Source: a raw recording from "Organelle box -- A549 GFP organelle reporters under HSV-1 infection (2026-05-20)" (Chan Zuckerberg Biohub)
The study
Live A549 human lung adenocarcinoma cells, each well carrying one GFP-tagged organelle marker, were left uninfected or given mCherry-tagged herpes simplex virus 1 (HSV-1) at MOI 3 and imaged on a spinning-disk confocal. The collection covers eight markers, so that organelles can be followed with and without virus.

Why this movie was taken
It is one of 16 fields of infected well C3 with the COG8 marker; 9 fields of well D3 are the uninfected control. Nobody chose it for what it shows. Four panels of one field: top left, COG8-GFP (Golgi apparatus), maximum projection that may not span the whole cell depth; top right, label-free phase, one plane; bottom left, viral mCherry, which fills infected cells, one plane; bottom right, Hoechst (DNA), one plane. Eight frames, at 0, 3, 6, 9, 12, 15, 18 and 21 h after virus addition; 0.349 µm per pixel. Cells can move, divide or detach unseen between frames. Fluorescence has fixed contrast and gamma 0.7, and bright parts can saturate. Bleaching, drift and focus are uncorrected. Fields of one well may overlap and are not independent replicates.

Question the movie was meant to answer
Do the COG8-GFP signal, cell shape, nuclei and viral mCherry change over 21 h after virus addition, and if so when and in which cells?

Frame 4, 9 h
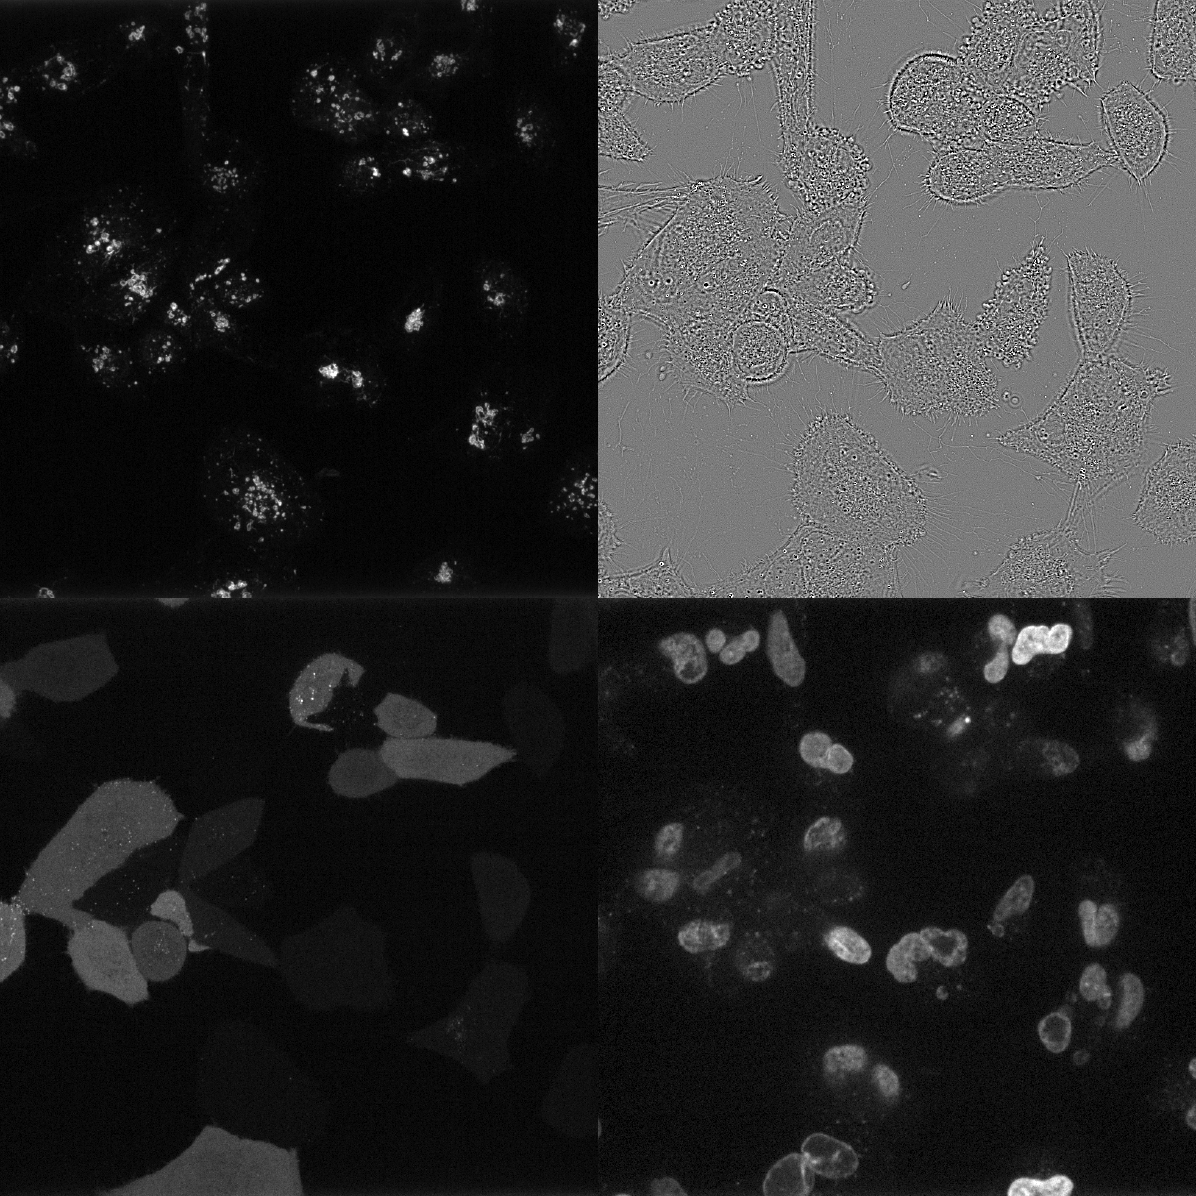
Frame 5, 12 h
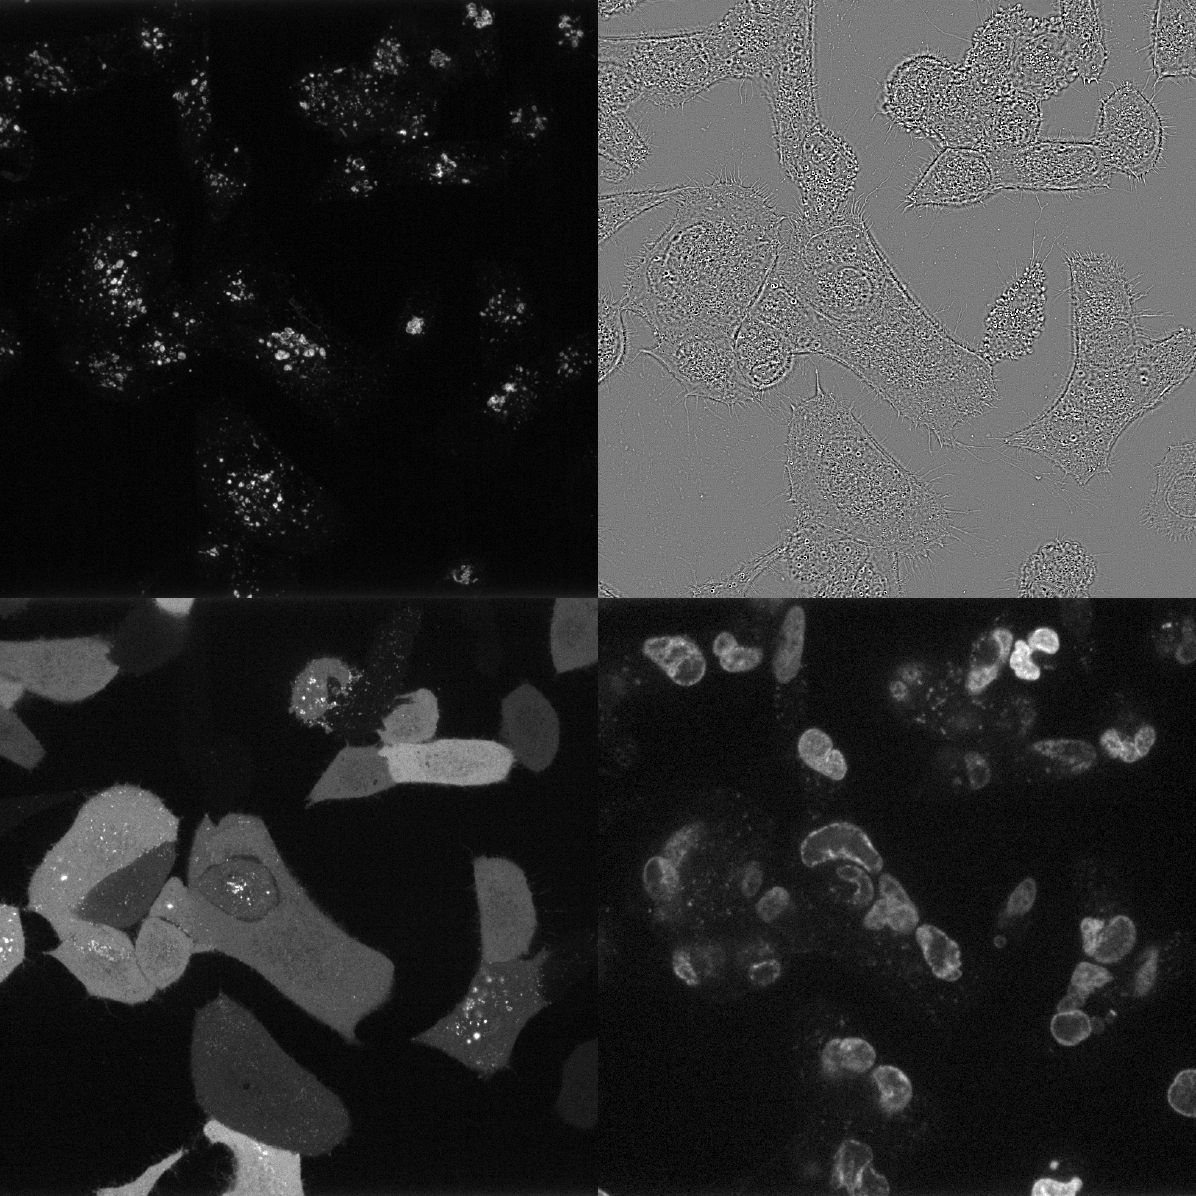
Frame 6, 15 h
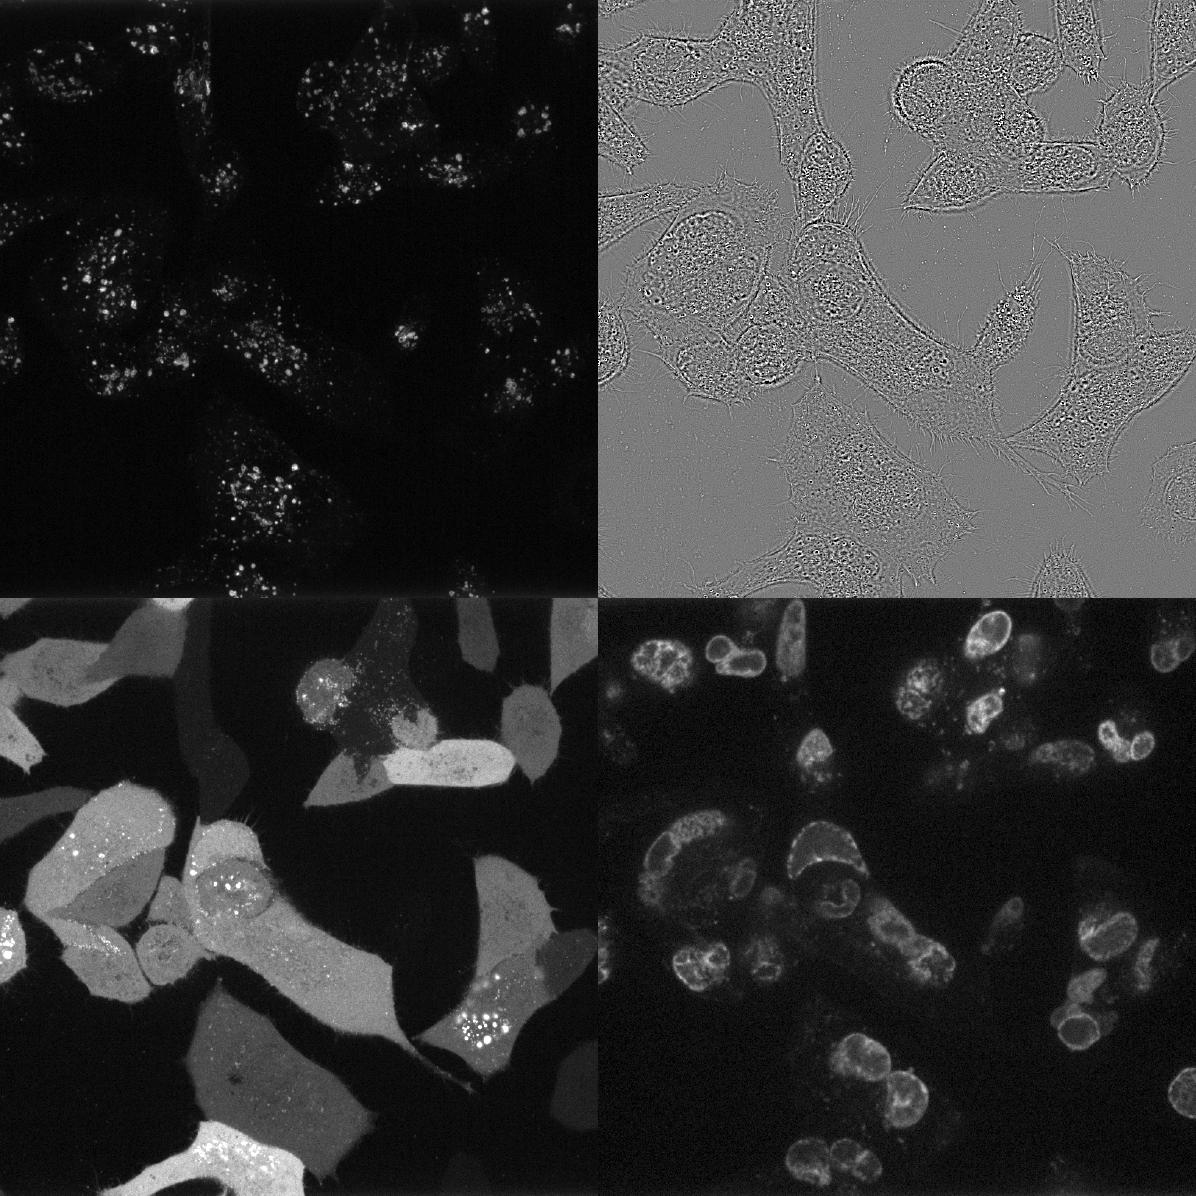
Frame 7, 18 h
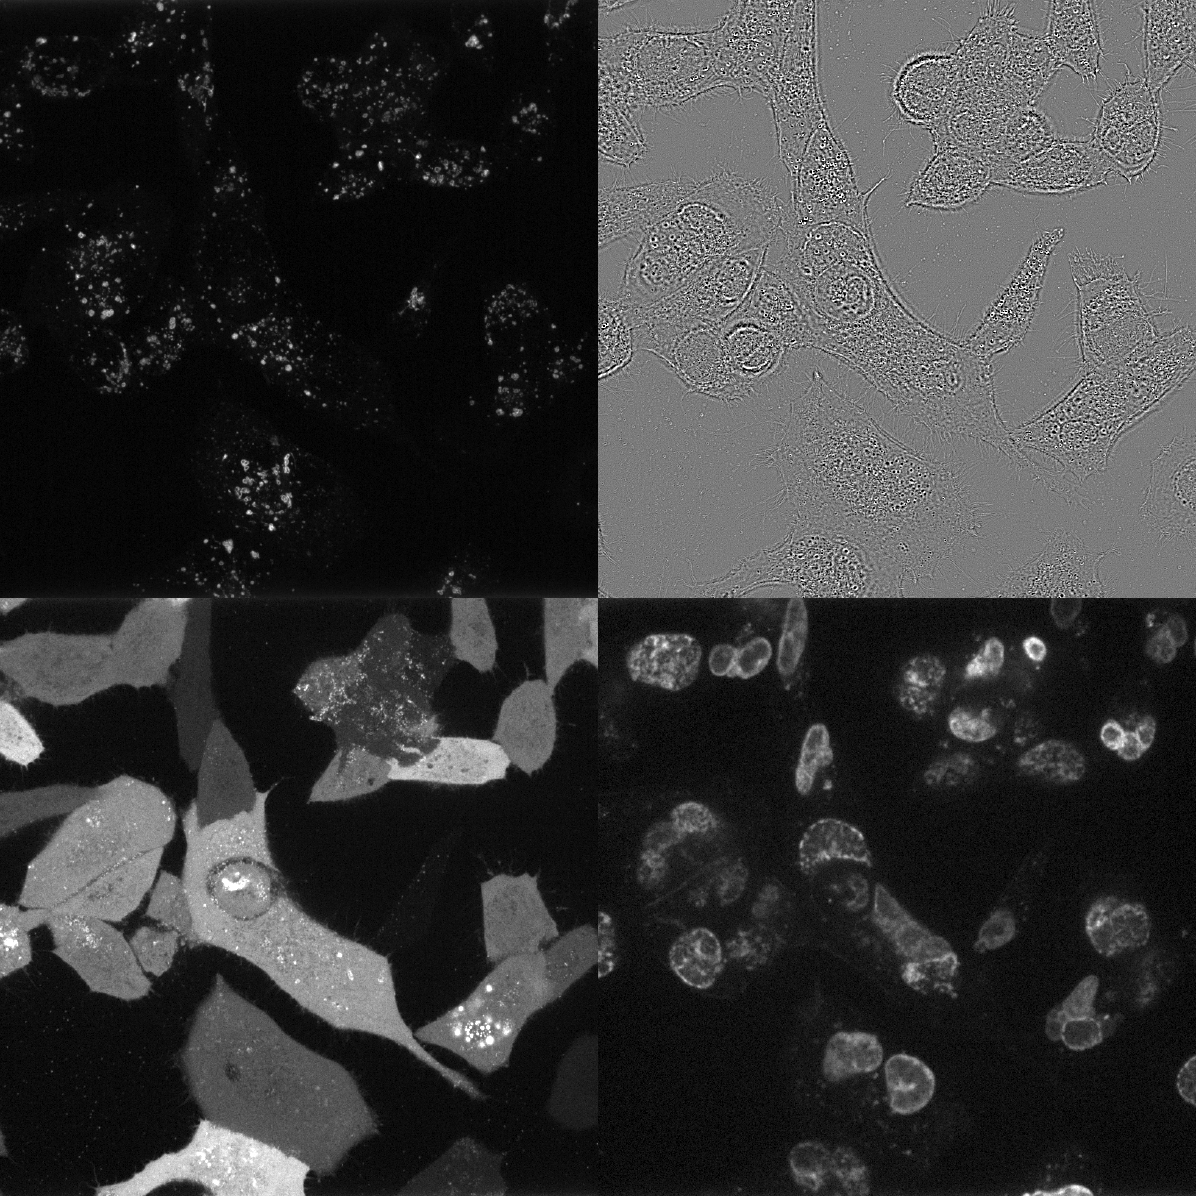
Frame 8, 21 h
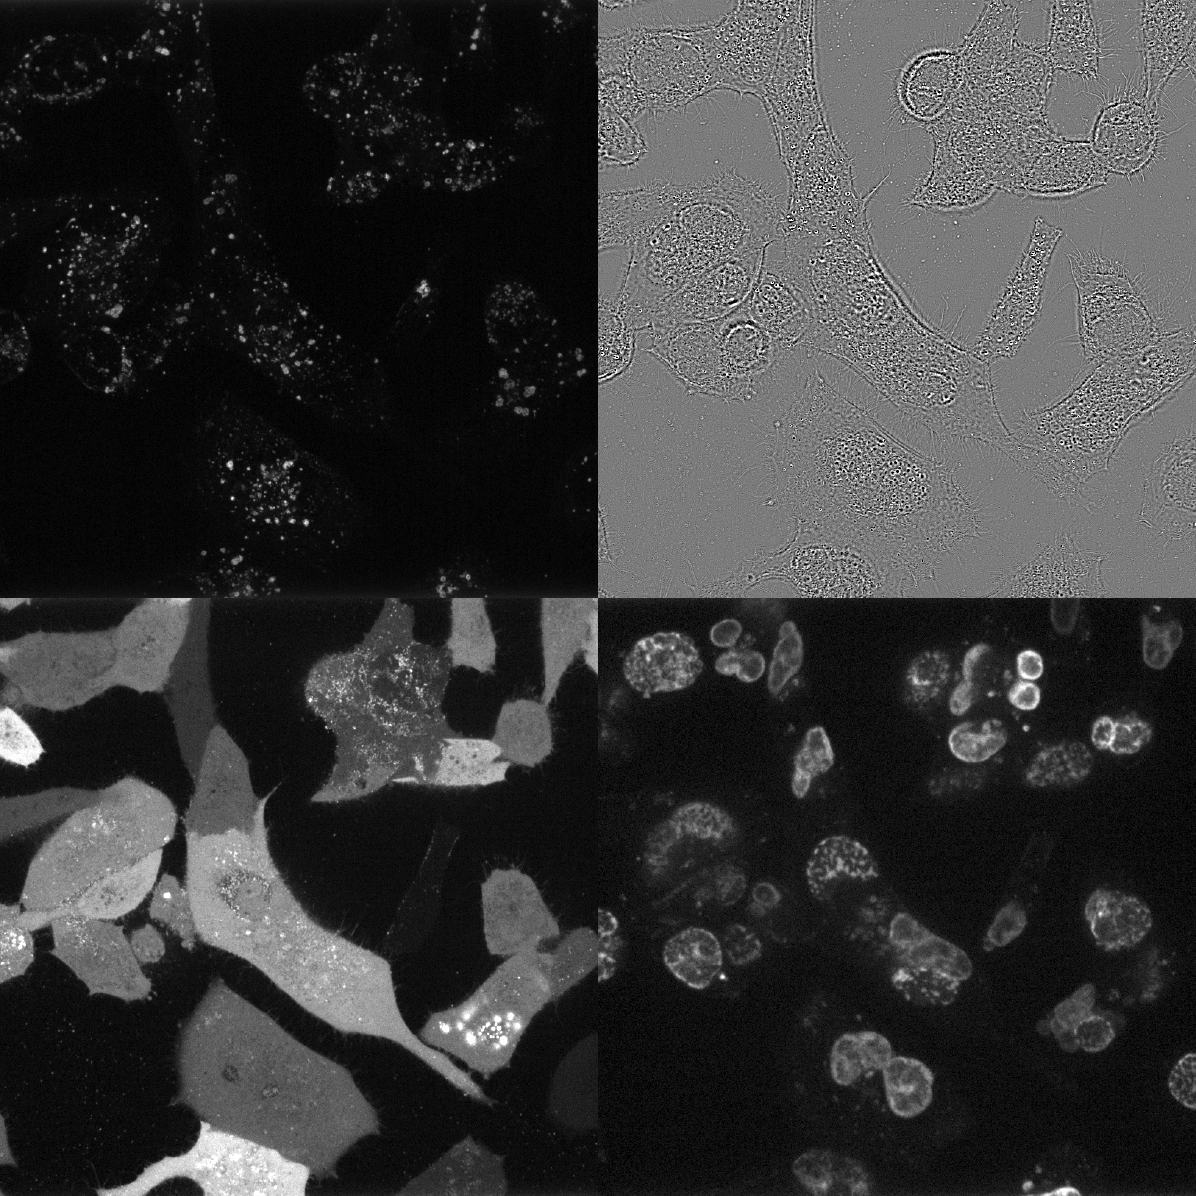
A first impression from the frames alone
A syncytium appears to enclose a whole infected cell, which then loses its identity. Seen: a round cell with its own boundary and mCherry puncta lies inside the syncytium's outline at 12–15 h, with a syncytial nucleus bent around it. At 18 h a dark surrounding gap is clear and its puncta form an irregular mass. At 21 h the outline and mass have largely gone, leaving a slightly dimmer core with small puncta near its former edge. Known: entosis gives the host a crescent nucleus and can end in digestion. Inference: an HSV-1 syncytium may internalise a neighbour that did not fuse, then digest or fuse with it. Stacking and focal-plane exit remain possible because mCherry and Hoechst are single planes. The entry itself fell between 9 and 12 h.

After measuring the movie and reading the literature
Fused infected cells surround an unfused neighbour
In two places in one well of herpes-infected lung cells, a fused multinucleate cell came to surround, in the imaged plane, a neighbouring infected cell that kept its own boundary and nucleus for hours; whether the pocket ever sealed or the inner cell was digested is not shown.

Limits first. The claim rests on 2 cells in 4 infected fields of one well, among roughly 80 infected nuclear objects, with the closing step seen in 1. Sealing, fusion as the cause, and digestion could not be tested: mCherry and Hoechst are single planes every 3 h, with no membrane or lysosome marker. Controls lack a cytoplasmic label, so absence there is not testable. An automatic search for more cases failed.

The first reader saw a whole infected cell inside an HSV-1 syncytium that then lost its identity. The first part largely holds. The round body has its own nucleus, COG8 cluster and boundary and probably comes from an adherent neighbour seen at 6 h. At 9 h it has a free, blebbing right edge and brighter infected cells around the rest (60% of directions). At 12 h host-level mCherry surrounds it in plane (99%) and the host nucleus is bent.

The enclosure then reverses. At 15 and 18 h the right wall is 0.09-0.33 and 0.29-0.47 of host, against 0.93-1.05 at 12 h and 0.61-0.87 at 21 h. This looks like a pocket with an open side, not a stable sealed vacuole; a shift of the section could also open and close such a wall.

In field C_3_15 a spread infected cell sits in a concavity of a large syncytium with a free edge from 6 to 18 h. At 21 h the fraction bordered by host rises from 82 to 89%, with a host wall of about 0.45-0.9 beyond a gap. The mCherry edge moves out 9-21 px while sharpness is unchanged, though the phase edge does not follow on every line. The inner nucleus stays intact.

I favour neighbours fusing and spreading round an unfused cell over entosis, as inference from geometry. Stacking remains possible.

On fate, the main cell's core is 0.82 of host at 21 h, as at 12 and 18 h (0.83), though the 15 h value is within host spread and a cruder disc measure varies more. This argues against free mixing. The smaller mottled ring fits a cut through the cap of the cell. COG8 loss by 18 h and a spotted nucleus leave degeneration open.

Nearest opened paper: SARS-CoV-2 syncytia internalising lymphocytes. An infected neighbour of the same kind, in HSV-1, is what is left as new, after ten searches of open papers only. Z-stacks every few minutes with a membrane marker and a dye in the medium would decide it.

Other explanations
1. Entosis or active uptake into a closed vacuole (about 20%). For: round inner cell, crescent nucleus, dark gap, the published criteria. Against: open side at 15-18 h; the C_3_15 cell was spread and edge-exposed first. Not tested with inhibitors.
2. Stacking: the cell lies on or under the syncytium, no real enclosure (about 25%). For: one plane, a wall that comes and goes, incomplete enclosure at 21 h. Against: sharp gap and surrounding host in the same plane, host nuclei displaced or bent in both cases.
For the 18-21 h change in the main cell:
3. Grazing section through the cap of the round cell (about 50%). For: smaller ring, mottled part-gap, mottled host nucleus, core/host ratio unchanged. Against: no global loss of Hoechst or phase sharpness, so the movement would be local; mottled nuclei also appear elsewhere.
4. Degeneration or digestion (about 35%). For: COG8 loss by 18 h in the projection, nucleus reduced to spots, bright mass gone. Against: core mCherry persists; COG8 falls in infected cells generally; no lysosome marker.
5. Late fusion with the host (about 15%). Against: the core stays about 18% dimmer.
6. Vacuole or nucleus mistaken for a cell: rejected, as it has its own nucleus and Golgi marker.

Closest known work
Nearest opened: PMC8684830, commentary: SARS-CoV-2 syncytia internalise lymphocytes as cell-in-cell structures, and the lymphocytes die, by time-lapse. Same: a virus-made syncytium encloses a whole cell. Left as new: HSV-1, an infected cell of the same kind, enclosed from an open bay while adherent. Its primary paper could not be opened.
PMC7563411 (opened): entosis review; crescent host nucleus, vacuole, no membrane fusion, inner cell may survive. Same look; no virus or syncytium in the passages found.
PMC10907354 (opened): entosis mechanisms; no virus passage found by word search.
PMC13556964 (opened): syncytium-forming HSV-1 review; no cell-in-cell, entosis or engulfment passage found.
PMC5505699 (abstract only): adherent cells can host in mitotic entosis; uninfected.
PMC3312246 (abstract only): phagocytosis-like uptake of herpesviruses in ocular cells, not of whole cells.

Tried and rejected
Automatic gap-radius tracing locks on puncta and the free edge at 15 and 21 h; ray profiles and hand-placed boxes used instead. An automatic search of all four fields for surrounded regions returned no output, so other cases were sought only by eye. The enclosed fraction is sensitive to thin walls. Global defocus tested and not found. Field overlap: edge strip only. A multinucleate group in C_3_2 and overlapping cells in C_3_15 were enlarged and are not enclosed cells.

